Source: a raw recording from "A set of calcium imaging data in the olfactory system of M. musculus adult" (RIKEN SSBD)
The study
In vivo two-photon GCaMP imaging of the adult mouse olfactory system (sensory neurons, their axon terminals in glomeruli, mitral/tufted cells), comparing activity during nasal airflow and during odors at several dilutions.

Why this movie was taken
One of a series pairing two benzaldehyde/ethyl hexanoate mixtures (BZehx, EHXbz) with periodic or continuous airflow. This one is BZehx 1:10000 (label-inferred; proportions unknown), periodic airflow, one artificial sniff per 0.6 s (inferred). The cells are mitral/tufted, probably dendrites in glomeruli (inferred). Both panels show the same 509 x 24 µm strip, 0.66 µm per pixel, enlarged 3x. Top, gray: GCaMP fluorescence (brighter with more calcium), lightly smoothed. Bottom: dF/F against the 41-46 s mean, 4 µm blur: black no change, red +30%, yellow +80%, white +150% or more, blue -25%, cyan -50%. 188 frames, 0.106 s apart, each a mean of 3 scans, cover 41.0-60.8 s of a 315 s recording. The first of six odor presentations is inferred to start near 48 s; no stimulus or breathing trace exists. No motion or bleaching correction; detector offset not subtracted.

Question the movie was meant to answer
Does fluorescence change around the inferred odor presentation or with the sniff rhythm, and if so where, when and in which direction?

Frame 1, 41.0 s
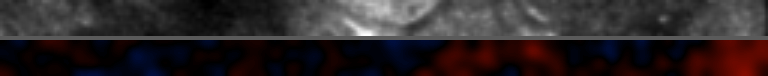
Mitral and tufted cells are the output neurons of the olfactory bulb. Each normally sends one apical dendrite into a single glomerulus, where axons of sensory neurons sharing one odorant receptor release glutamate, directly or through external tufted cells, and depolarise the tuft; calcium enters and GCaMP brightens. Periglomerular and granule cells inhibit this output, so an odor can also push calcium below rest. Airflow alone can drive the system, because many sensory neurons respond to mechanical force as well as odor; earlier imaging found airflow responses in about half of glomeruli (reviewed in PMC13116878). The experiment pulses air about every 0.6 s, then adds the benzaldehyde/ethyl hexanoate mixture, asking which tufts follow the airflow and which the odor.

The network is now in its pre-odor state, presumably under airflow alone. The brightest tissue, a rounded area some 70 µm wide bordered by curved processes, is probably a glomerulus with its dendrites; its brightness reflects GCaMP content as well as calcium, and it sits near its own baseline. Calcium is mildly raised, about 10-15%, in a glomerulus-sized patch at one end of the strip, and more weakly beside the bright area. This could be a sniff-driven or spontaneous transient, or slight tissue movement; one frame cannot tell. Elsewhere small scattered deviations look like noise.

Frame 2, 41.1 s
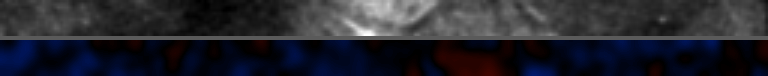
The tufts remain in the pre-odor state, and the mild elevation at the end of the strip has gone, falling from about 11% above baseline to zero within 0.1 s. The glomerulus at the opposite end and the tissue flanking the bright glomerulus slipped about 4% below their means in the same step, while the bright glomerulus itself did not. Glomeruli falling together could be leaving a shared airflow-driven peak as sensory input wanes. The bulb moving with the air pulse could look similar, but the tissue shows no measurable sideways shift between these two frames. The change is too small for its speed to decide: the faster GCaMP variants can lose much of a small signal in a frame or two, and noise adds several percent.

The neuropil beside the bright area behaves differently, keeping part of its elevation, about 4%. Calcium there may still be raised from its own earlier activity, but two frames cannot separate this from a slight focus offset.

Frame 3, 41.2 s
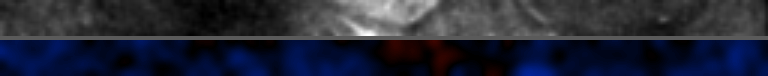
Most glomeruli have reached a shallow trough, probably the low point between two air pulses. Both end glomeruli and the tissue flanking the bright glomerulus lie 6-7% below their means, whereas the bright glomerulus is about 3% above its own. This is probably not odor-evoked inhibition, since no odor is expected yet. The baseline averages over several air pulses, so tufts driven by each pulse should sit below it between pulses, and a glomerulus with the opposite phase should sit above it. In companion recordings under continuous airflow, regular swings of this kind are missing, which argues against heartbeat or free breathing as the source. The pulse could still rock the bulb slightly in depth, since the thin curved process beyond the bright glomerulus dims in the same step; that process may equally be a dendrite whose own calcium falls.

The mild elevation beside the bright glomerulus has shrunk to small remnants at its border. Its fade over about 0.2 s could be calcium being cleared after brief activity.

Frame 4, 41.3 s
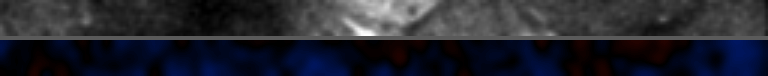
The tufts show no clear calcium event; they are still at rest before the odor, and the shallow trough is lifting unevenly. The glomerulus at one end of the strip is back near its mean, the opposite end remains about 7% low, and a very faint rise has appeared in the dim tissue between the bright glomerulus and that end. If the trough marks the gap between air pulses, glomeruli may recover at different phases, but differences this small within 0.1 s are also within noise.

Some tissue movement contributes here: the structures around the bright glomerulus shift sideways by about 0.2 µm, and the dark spots inside it look sharper. That is far too little to carry one glomerulus over another, though a matching shift in depth could alter brightness by a few percent. The remnants beside the glomerulus are nearly gone, so if calcium was raised there, it has now cleared.

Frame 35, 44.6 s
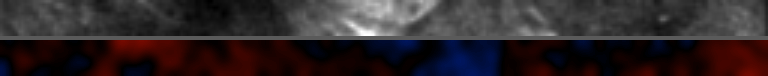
The tufts are still in their pre-odor state about 3 s later, but their small deviations prove to be regular: most glomeruli rise and fall by about 10% peak to trough every 0.6 s, as expected if each air pulse drives their sensory axons. The frame catches a high phase, with the end that was low at 41.3 s now about 9% above its mean. The bright glomerulus swings the other way and lies about 4% low. Inhalation of clean air can suppress as well as excite bulb neurons in other work (PMC6597857), so opposite signs are plausible. A pulse-driven movement in depth is not excluded, because a thin process in the dim neuropil also becomes more visible at this phase.

The neuropil beside the bright glomerulus, a patch about 50 µm wide with a sharp edge, behaves differently. It brightened by about 11% for some 0.3 s around 44.1 s and now sits about 6% low. Its changes do not keep strict 0.6 s timing, so this glomerulus may fire brief spontaneous bursts, perhaps through external tufted cells; the present dip may be little more than its quiet level between them.

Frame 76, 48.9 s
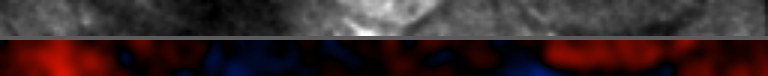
Two separate patches of neuropil have probably begun the first odor response, roughly 0.9 s after the inferred onset. One, near the end of the strip beyond the dark tissue, and another, about 80 µm wide past the curved processes on the other side of the bright glomerulus, rose together to about 12-15% above baseline, locally over 20% in the first, within a single 0.1 s frame. For the second that is several times its pre-odor fluctuation, and it brightens as a unit up to a dark curved border. This fits sensory axons of two receptor types releasing glutamate onto their tufts, directly or through external tufted cells, and opening calcium channels.

The neuropil between the bright glomerulus and the curved processes was active earlier, on its own. It brightened as a whole to about 18% above baseline at 47.2 s and again at 47.8 s, each time for some 0.3 s, while its neighbours showed only their small 0.6 s swings. Such isolated events look like spontaneous or irregularly airflow-driven bursts, so not every burst in this strip needs odor.

The bright glomerulus barely changes now, suggesting selective input, and the weak dips elsewhere are too small to call inhibition. An air-pulse response remains possible; calcium that persists or builds would favor odor.

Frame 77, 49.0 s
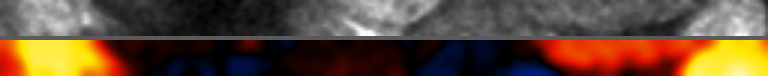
A strong calcium response has now developed in two glomeruli, and a third has strengthened more slowly. The patch beyond the dark tissue climbed from about 15-20% to 80-100% above baseline in 0.1 s. At the opposite end of the strip, a glomerulus that was barely above rest one frame ago jumped to a similar level, filling a rounded area with a curved edge. The patch next to it reached only about 40%. The tufts therefore differ in latency and steepness, probably because their receptors differ in affinity for the mixture. The abrupt rise suggests many dendrites firing a near-synchronous burst, probably amplified by external tufted cells and gap junctions, although GCaMP's nonlinearity exaggerates it.

The bright central glomerulus stays near baseline with its outline intact, so movement cannot explain this. The size, far above both the 0.6 s swings and the isolated pre-odor bursts, favors odor over airflow alone. The weak dips between active glomeruli remain no larger than noise, so lateral inhibition is not yet evident.

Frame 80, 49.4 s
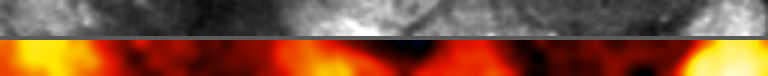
The odor response is now spreading in sequence, with early glomeruli already fading as later ones join. The two end glomeruli climbed further by 49.2 s, one to at least 150% above baseline, then began to fall. The tissue on the dark side of the bright glomerulus jumped from near rest to about 40% in one frame and peaked near 60-75% at 49.3 s. It stops along an oblique line beside the bright curved process, the same line where the small 0.6 s swing reverses sign before the odor, so this is probably a separate glomerulus abutting the bright one. The bright glomerulus itself stays near baseline, as expected if its receptor is not driven by this mixture. Across its other dark border, the late patch reached about 33% only at 49.4 s. That neuropil also burst by about half as much without odor, so its link to odor is less secure, although it responds at a similar time in companion recordings.

Such lags, up to 0.4 s, probably reflect weaker receptor binding, slower recruitment by external tufted cells or early inhibition. In other work, such latencies within a sniff can carry odor identity.

The third patch fell from about 40% to 12%, quickly enough for calcium clearance once firing stopped; inhibition may have ended that firing. The faint rise elsewhere could be scattered light or weak activity.

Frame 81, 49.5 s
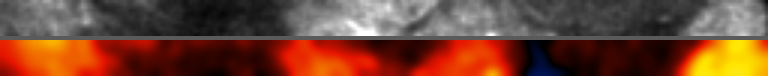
Most of the odor response is now declining, while the late glomerulus across the dark curved process is still taking up calcium. Both end glomeruli and the one flanking the bright glomerulus lost roughly a quarter to a third of their signal in 0.1 s. That pace suits tufts whose burst has ended and which are clearing calcium as GCaMP releases it. The late patch climbed from about 33% to nearly 40%, locally 50%. This opposite course argues against a shared focus shift and suggests its drive arrived later, or that it belongs to the next air pulse, due about 0.6 s after the first rise.

The third patch is nearly back to rest. A narrow strip between it and the late glomerulus, which holds thin processes, slipped locally several percent below baseline. That strip swung at least as far every 0.6 s before the odor, and it is near the same phase now, so its ordinary airflow-linked cycle explains the dip without lateral inhibition.

The faint rise in the dark tissue shrank as its neighbours dimmed, favoring scattered light or weak shared activity.

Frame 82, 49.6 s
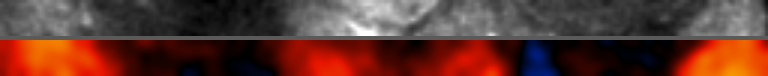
All the responding glomeruli are now losing calcium, including the late one across the dark curved process, whose tufts stopped gaining calcium only about 0.1 s after nearing 40%. It is back near 23%, while the end glomeruli remain roughly 40-55% above baseline. Its drive was therefore brief as well as late. No glomerulus shows a second rise yet, although the next air pulse may be due about now.

The narrow strip beside it is at its trough, about 5% below baseline and locally 10%. It went as low every 0.6 s before the odor, so local inhibition by periglomerular cells need not be invoked there, nor as the cause of the late burst's end. The strip is only about 20 µm wide, narrower than a typical glomerulus, and lies by a dark border where thin processes run, so either calcium in those dendrites or a small pulse-linked movement could make it cycle.

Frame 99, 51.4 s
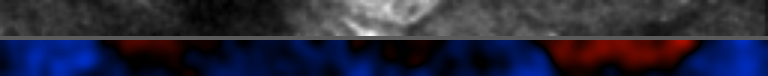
The odor response came back in a second wave before ending. At 49.7-49.8 s the end glomerulus beyond the dark tissue regained its first peak, above 80%, the opposite one reached about 110%, and the glomerulus flanking the bright one and the third patch rose to about 35% and 20%. The late glomerulus did not clearly rejoin. The waves are roughly 0.6 s apart, so one per air pulse is possible; but companion recordings under continuous airflow also show two waves, so pulsed odor delivery or circuit dynamics may set the pace. Calcium then fell by about half every 0.1 s and reached baseline near 50.3-50.4 s.

Both end glomeruli next fell below their pre-odor level, one to about 19% at 50.8-50.9 s and the other to about 12% at 51.3 s. Pumping calcium out would only return the tufts to rest, so this suggests lost baseline drive: periglomerular or granule-cell inhibition, potassium currents after the burst, or weaker release from adapted or presynaptically inhibited sensory axons. The dips match the responding areas and outlast a full 0.6 s cycle, which is hard to get from rhythmic movement.

The third patch does the opposite: it has risen again, to about 10%, since about 51.0 s. The same delayed rise appears in the companion recordings, so it is probably a genuine late excitation, perhaps a rebound or an odor-offset response.

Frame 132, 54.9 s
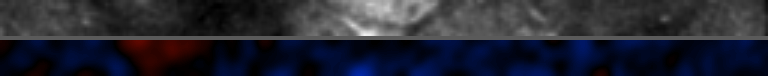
The tufts have largely returned to their pre-odor calcium level, but the two end glomeruli recovered at different rates. Averaged over whole 0.6 s cycles, the one beyond the dark tissue was back within 2% of baseline by about 53 s, whereas the opposite one, about 12% low at 51.5 s, is still about 6% low. Fading inhibition, closing potassium channels or recovering release from sensory axons could restore baseline drive this way, at a pace set by each glomerulus. The recovery is slow and glomerulus-specific, unlike the rhythmic swings superimposed on it, which carry the opposite end from about 10% below baseline to just above it and back again between 54.6 and 55.0 s.

Thin processes and a small bright spot that were faint at 51.4 s are distinct now. They brighten and fade with the rhythm, so they mark its phase rather than a lasting change of focus, although some movement in depth within each cycle remains possible.

The third patch kept its delayed rise until about 52 s and lost it by about 53.5 s. A mild rise in dim neuropil beside the dark tissue is within flicker, and no comparable odor burst occurred.

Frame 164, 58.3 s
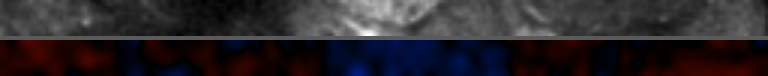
The tufts continue their small airflow-linked cycle near the pre-odor calcium level about 9 s after the odor burst, and no second burst has occurred. Both end glomeruli are now about 5% above baseline, while the bright glomerulus and the late one beside it sit about 5% below.

This pattern is one phase of the rhythm. At 57.9-58.0 s the late glomerulus was up about 6% and the end glomerulus on that side was down about 13%; both reversed within 0.3 s, about half of a 0.6 s cycle. The same arrangement was present at 44.6 s, and the opposite sign in the bright glomerulus is as clear after the odor as before it. The swings change sign sharply at glomerular borders and are missing from companion recordings under continuous airflow, which favors sensory input driven by each air pulse over heartbeat or breathing. The thin processes beyond the late glomerulus sharpen as the signs reverse, so a small pulse-linked movement may add to it.

The end glomerulus on the late glomerulus's side still averages about 4% low over whole cycles, well short of its deficit just after the odor. The earlier dip was therefore a real downward step beneath the rhythm, not just one of its troughs.

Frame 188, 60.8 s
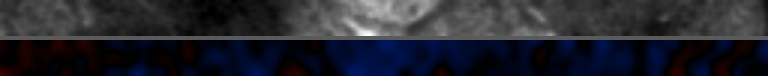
The tufts end the movie near their resting calcium level, still cycling with the air pulses and without a second odor burst. The end glomerulus beyond the dark tissue rose from baseline at 60.5 s to about 6% above it at 60.7 s, then lost most of that within 0.1 s. The opposite end climbed over the same frames from about 8% below baseline to 2% above.

At 60.7 s both the pattern of rises and dips and the shape of the thin processes beyond the late glomerulus resembled those at 58.3 s. The 2.4 s gap equals four air-pulse periods, as a pulse-locked system should show. Because structure returns along with signal, cyclic tissue movement may contribute to the airflow-driven calcium.

The bright and late glomeruli stay about 5% low at this phase, part of it a lasting decline of about 3-4% since the odor. The end glomerulus beyond the dark tissue has fully recovered, so bleaching that dims everything equally is not the explanation; a sideways drift of about 0.2 µm since the odor, or reduced drive, could be. The two-wave response between 48.9 and 50.3 s remains the only strong calcium response, its glomeruli differing in latency and strength.

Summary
Mitral and tufted cells send apical dendrites into glomeruli, where receptor-specific sensory axons excite them and local interneurons restrain them; GCaMP reports the resulting calcium. From 41 s to about 48.9 s most glomeruli showed small swings, about 10% peak to trough, every 0.6 s. The bright central glomerulus swung the opposite way, and its neighbour, the late glomerulus, gave irregular isolated bursts of up to 18%, at 47.2 and 47.8 s.

At 48.9-49.0 s a strong response began. Both end glomeruli jumped first, one to at least 150% above baseline. The glomerulus flanking the bright one peaked at 49.3 s and the late one at 49.5 s, while a third, weaker patch rose early and faded by 49.5 s. The bright glomerulus did not respond. A second wave at 49.7-49.9 s re-excited all responders except the late one, and calcium reached baseline by about 50.3-50.4 s. Both end glomeruli then dipped below rest, for about 2 s at one end and more than 5 s at the other, while the third patch rose again by about 10% near 51.0-51.8 s. No further burst occurred.

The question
Yes to both, with limits. Fluorescence rises around the inferred odor presentation in five places, by about 40% to at least 150%, between 48.9 and 50.3 s, far above pre-odor swings. A decrease follows in both end glomeruli, deepest at 50.8-51.4 s (12-19%), and a small delayed increase in the third patch.

Fluorescence also follows a 0.60 s rhythm across most of the strip before and after the odor. It is present in both recordings with periodic airflow and absent in both with continuous airflow, so the air pulses cause it, not heartbeat or free breathing. Its sign reverses at the border of the bright glomerulus, and the map is the same before and after the odor, which favors glomerulus-specific calcium. Movement in depth with each pulse is not excluded, because thin processes brighten and fade with it; sideways shifts stay within about 0.4 µm. Odor timing is inferred, and one presentation gives no measure of reliability.

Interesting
1. The odor response comes in two waves roughly 0.6 s apart, then stops. Two waves also occur under continuous airflow, about 0.6-0.75 s apart, so the airflow pulse is not required; pulsed odor delivery or circuit dynamics could set them. Sure of the waves, unsure of the cause. Record the odor valve, and vary odor duration and pulse interval separately.

2. One glomerulus follows airflow in antiphase and ignores this odor, while its neighbours follow airflow in phase and respond. Clean-air inhalation suppresses some bulb neurons and sensory inputs in other work (PMC6597857), so airflow might lower its input or recruit inhibition. Sure of the signs, less sure that all of it is calcium. Image a calcium-insensitive marker alongside GCaMP to exclude movement, and image the sensory axons.

3. After the burst, strongly driven glomeruli fall below rest while the weak third patch gains a late rise. The rise recurs in all four recordings; the long dip at one end is much weaker or absent in the others. Feedback inhibition, reduced sensory release and release from lateral inhibition are possible. Block GABA-B receptors or silence periglomerular cells, and compare all six presentations.

4. Glomeruli differ in onset by up to 0.4 s. Receptor affinity could set latency, but the late glomerulus also bursts without odor. Give each odorant alone at several dilutions and average over presentations.

